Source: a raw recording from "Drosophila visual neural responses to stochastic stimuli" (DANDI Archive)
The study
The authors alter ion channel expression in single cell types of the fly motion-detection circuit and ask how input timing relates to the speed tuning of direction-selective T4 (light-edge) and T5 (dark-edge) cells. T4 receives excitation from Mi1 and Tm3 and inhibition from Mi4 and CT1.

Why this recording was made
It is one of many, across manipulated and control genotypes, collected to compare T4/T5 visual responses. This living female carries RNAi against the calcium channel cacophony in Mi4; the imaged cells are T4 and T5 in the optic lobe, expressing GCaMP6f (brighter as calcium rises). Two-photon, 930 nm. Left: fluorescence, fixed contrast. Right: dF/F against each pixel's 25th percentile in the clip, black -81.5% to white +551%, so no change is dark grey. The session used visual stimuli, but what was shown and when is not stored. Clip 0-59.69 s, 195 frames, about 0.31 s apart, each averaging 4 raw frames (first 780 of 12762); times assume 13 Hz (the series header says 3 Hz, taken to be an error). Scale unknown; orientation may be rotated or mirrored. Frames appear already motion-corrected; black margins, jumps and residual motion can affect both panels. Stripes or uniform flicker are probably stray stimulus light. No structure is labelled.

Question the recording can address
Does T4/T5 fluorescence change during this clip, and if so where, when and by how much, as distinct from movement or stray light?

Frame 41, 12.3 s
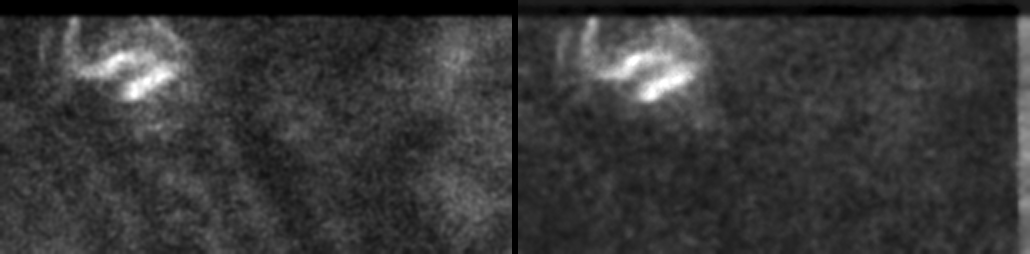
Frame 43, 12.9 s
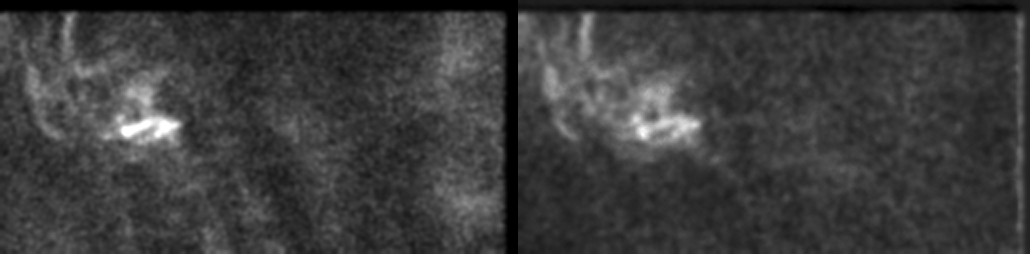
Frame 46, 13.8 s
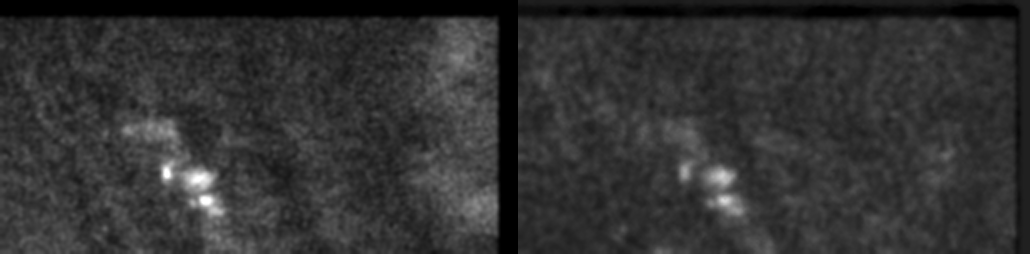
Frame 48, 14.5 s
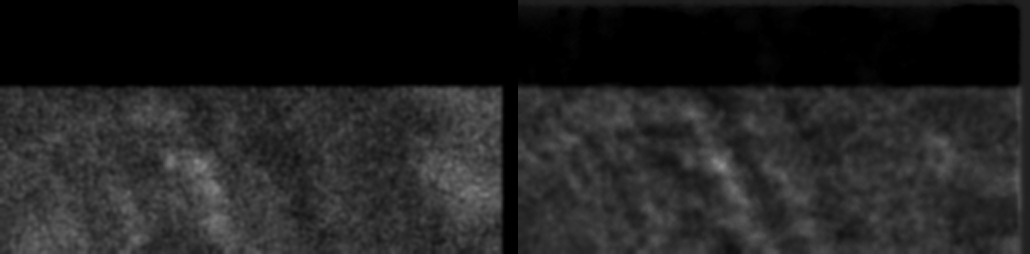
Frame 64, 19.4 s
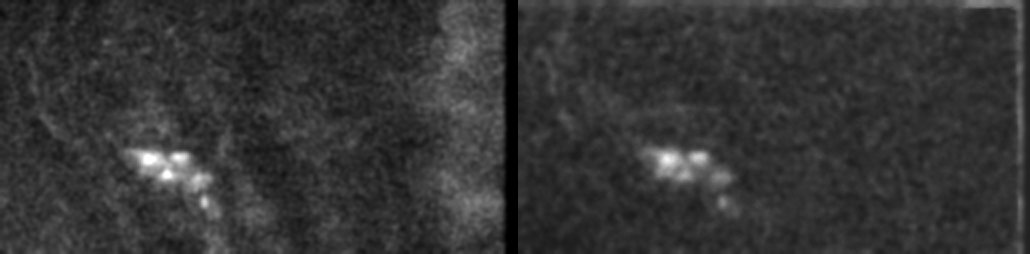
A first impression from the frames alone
Inward and outward sweeps seem to run along two neighbouring, laterally offset lanes. Seen: the inward light-phase sweep enters at the upper margin farther from the bright band (11.7-12.3 s), passes down oblique branches (12.9 s) and reaches a triplet of puncta (13.5 s). The outward sweep enters at the lower margin nearer the bright band (33.2-33.5 s), passes the hook/arch site (33.8-34.2 s) and the clump above it (34.8 s), and leaves at an upper-margin site nearer the bright band (35.4 s). The outward sweep at 45.2-47.7 s also uses the nearer strip. The hook site is near the ceiling outward (33.5-34.2, 45.8 s) but weak inward (13.5, 25.5 s). Known: T4/T5 terminals preferring opposite directions lie in separate lobula plate layers. Inference: the lanes may be adjacent layers, or dendrites and terminals in one plane, so lateral offset would read out direction preference without a stimulus log. The separation is incomplete, because both strips have some signal in both directions.

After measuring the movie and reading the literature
Opposite motion directions light neighbouring strips of fly brain
In one fly, activity sweeping one way and then the other lit two neighbouring strips of motion-detecting nerve cells, for both brightening and darkening, which fits the fly's already known direction-sorted brain layers; three of five other flies showed the same agreement.

Not testable here: layer identity, true stimulus direction, and repeatability within the fly. Two of six movies do not confirm the pattern for dark edges. The rest supports an ordinary explanation.

T4 and T5 cells are the fly's first motion detectors. Their terminals are sorted by preferred direction into four layers of the lobula plate, with light-edge (T4) and dark-edge (T5) cells of one direction sharing a layer. The first reader saw activity sweeping inward and outward along different strips and suggested layers.

Stray light inside the tissue ramps up, holds, ramps down and repeats at nearly the same frames in six of six movies. The likely protocol is a light edge then a dark edge one way, followed by both in reverse. That is inference, but it gives two independent tests, one per polarity.

In the main movie, activity in the first light sweep travels inward (rank correlation of position with time +0.95), and in the second dark sweep outward (-0.82); the second light sweep is outward but less uniform (-0.35), and fibres on the far side run against it (+0.64). The far strip mostly prefers the first direction and the near strip the second. The hook site responds about nine times more to the outward light sweep and four times more to the outward dark sweep. Strip centres lie 23-24 half-resolution pixels apart for both polarities. Strips defined from light edges alone predict dark-edge preference (+0.43 and -0.39; shift-null p=0.026, and 0.020 after re-registration). Quiet periods give no such structure.

Across the six movies, that sign prediction holds in four and the strip-level shift test passes in three. Controls are among those that agree, so the pattern is not specific to Mi4 knockdown. In the two that fail, dark-edge responses are near noise, so they neither support nor refute it.

The separation is incomplete. The lower part of the far strip does not prefer inward motion for light edges, and a triplet of puncta there answers light edges both ways, though it prefers inward for dark edges. Saturation, overlapping layers or slight depth movement suffice. Motion estimates for this movie disagree in some frames, and depth was not measured.

The best explanation is adjacent lobula plate layers with opposite preferred directions. This has long been known, and a recent study sorts terminals by direction and layer with the same kind of edges. The source paper could not be opened. What remains is practical: stimulus phase and direction strips can be partly recovered from unlogged recordings.

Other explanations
(1) Depth or lateral shift between sweeps: about 0.06. Against: 23-24 px offset vs median motion of 0.3 px, unchanged OFF contrast after re-registration (0.82 to 0.84), and a clear pattern in 15983250, where motion is at most 0.7 px. For: in the main movie two motion estimates disagree (max 5 px; 95th percentile 31 px in a check, probably mistracking on bright activity or black bars, not verified), and z was not measured.
(2) Dendrites and terminals in one plane: about 0.07 as the main cause; cannot be tested without a marker. Fibres at x<55 travel the other way in ON-b, so some non-terminal structures are probably in view.
(3) Order or adaptation (a always first): about 0.01; the near lane gains while the far lane loses.
(4) Stray light or noise: about 0.01; diffuse light was subtracted and the sham is null (rho 0.01).

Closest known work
Nearest: PMC13211874 (opened, passages): T4/T5 recordings start with ON and OFF edges in four directions, used to extract axon-terminal ROIs by contrast and direction preference, assigned to lobula plate layers A-D. Same logic and stimulus class; differs in having a log, repeats and C2/C3 block.
PMC7069908 (review, opened, passages): Maisak et al. 2013, T4/T5 calcium encodes a different direction in each lobula plate layer, identical for T4 and T5 lines. Same result; gratings and known orientation.
PMC5047565 (opened, passages): T4/T5 terminals activated in specific sublayers for cardinal directions; gratings, diagonal focus.
PMC5582866 (abstract only): four subtypes for four directions, both polarities; mechanism, not a map.
Left as new: nothing biological. Only the practical point that stimulus phase and direction strips can be partly recovered from unlogged archive recordings.

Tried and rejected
Pixelwise ON-OFF correlation failed in 15983387 (rho -0.04, 5% same sign, p=0.40) and was unconvincing in 15982747 (0.27, p=0.15); 15982449 gave 0.61, p=0.07; 15982791 0.53, p=0.045; 15983250 0.74, p=0.003. The first sham in a check (rho 0.24-0.50 in other movies, 0.29 in main) was inflated by overlapping quiet windows and replaced (-0.01 to 0.16). Travel direction is inconsistent across flies (15982747 ON-b +0.40; 15983250 opposite in sign to the main movie), so reversal of travel is claimed only for the main movie. Sustained activity at f51-72, f118-128 and f138-147 was left out of the lane test.
Processing: 4-frame averaging blurs fast travel and 1 px smoothing mixes pixels at the boundary; neither makes strips 23 px apart. Saturation compresses large peaks, so it can hide selectivity (triplet). Moved-back frames with black bars (25 raw frames here, 554 in 15982449) could shift local values; re-registration did not change the result. The excerpt (780 of 12762 raw frames) limits repeats to one.

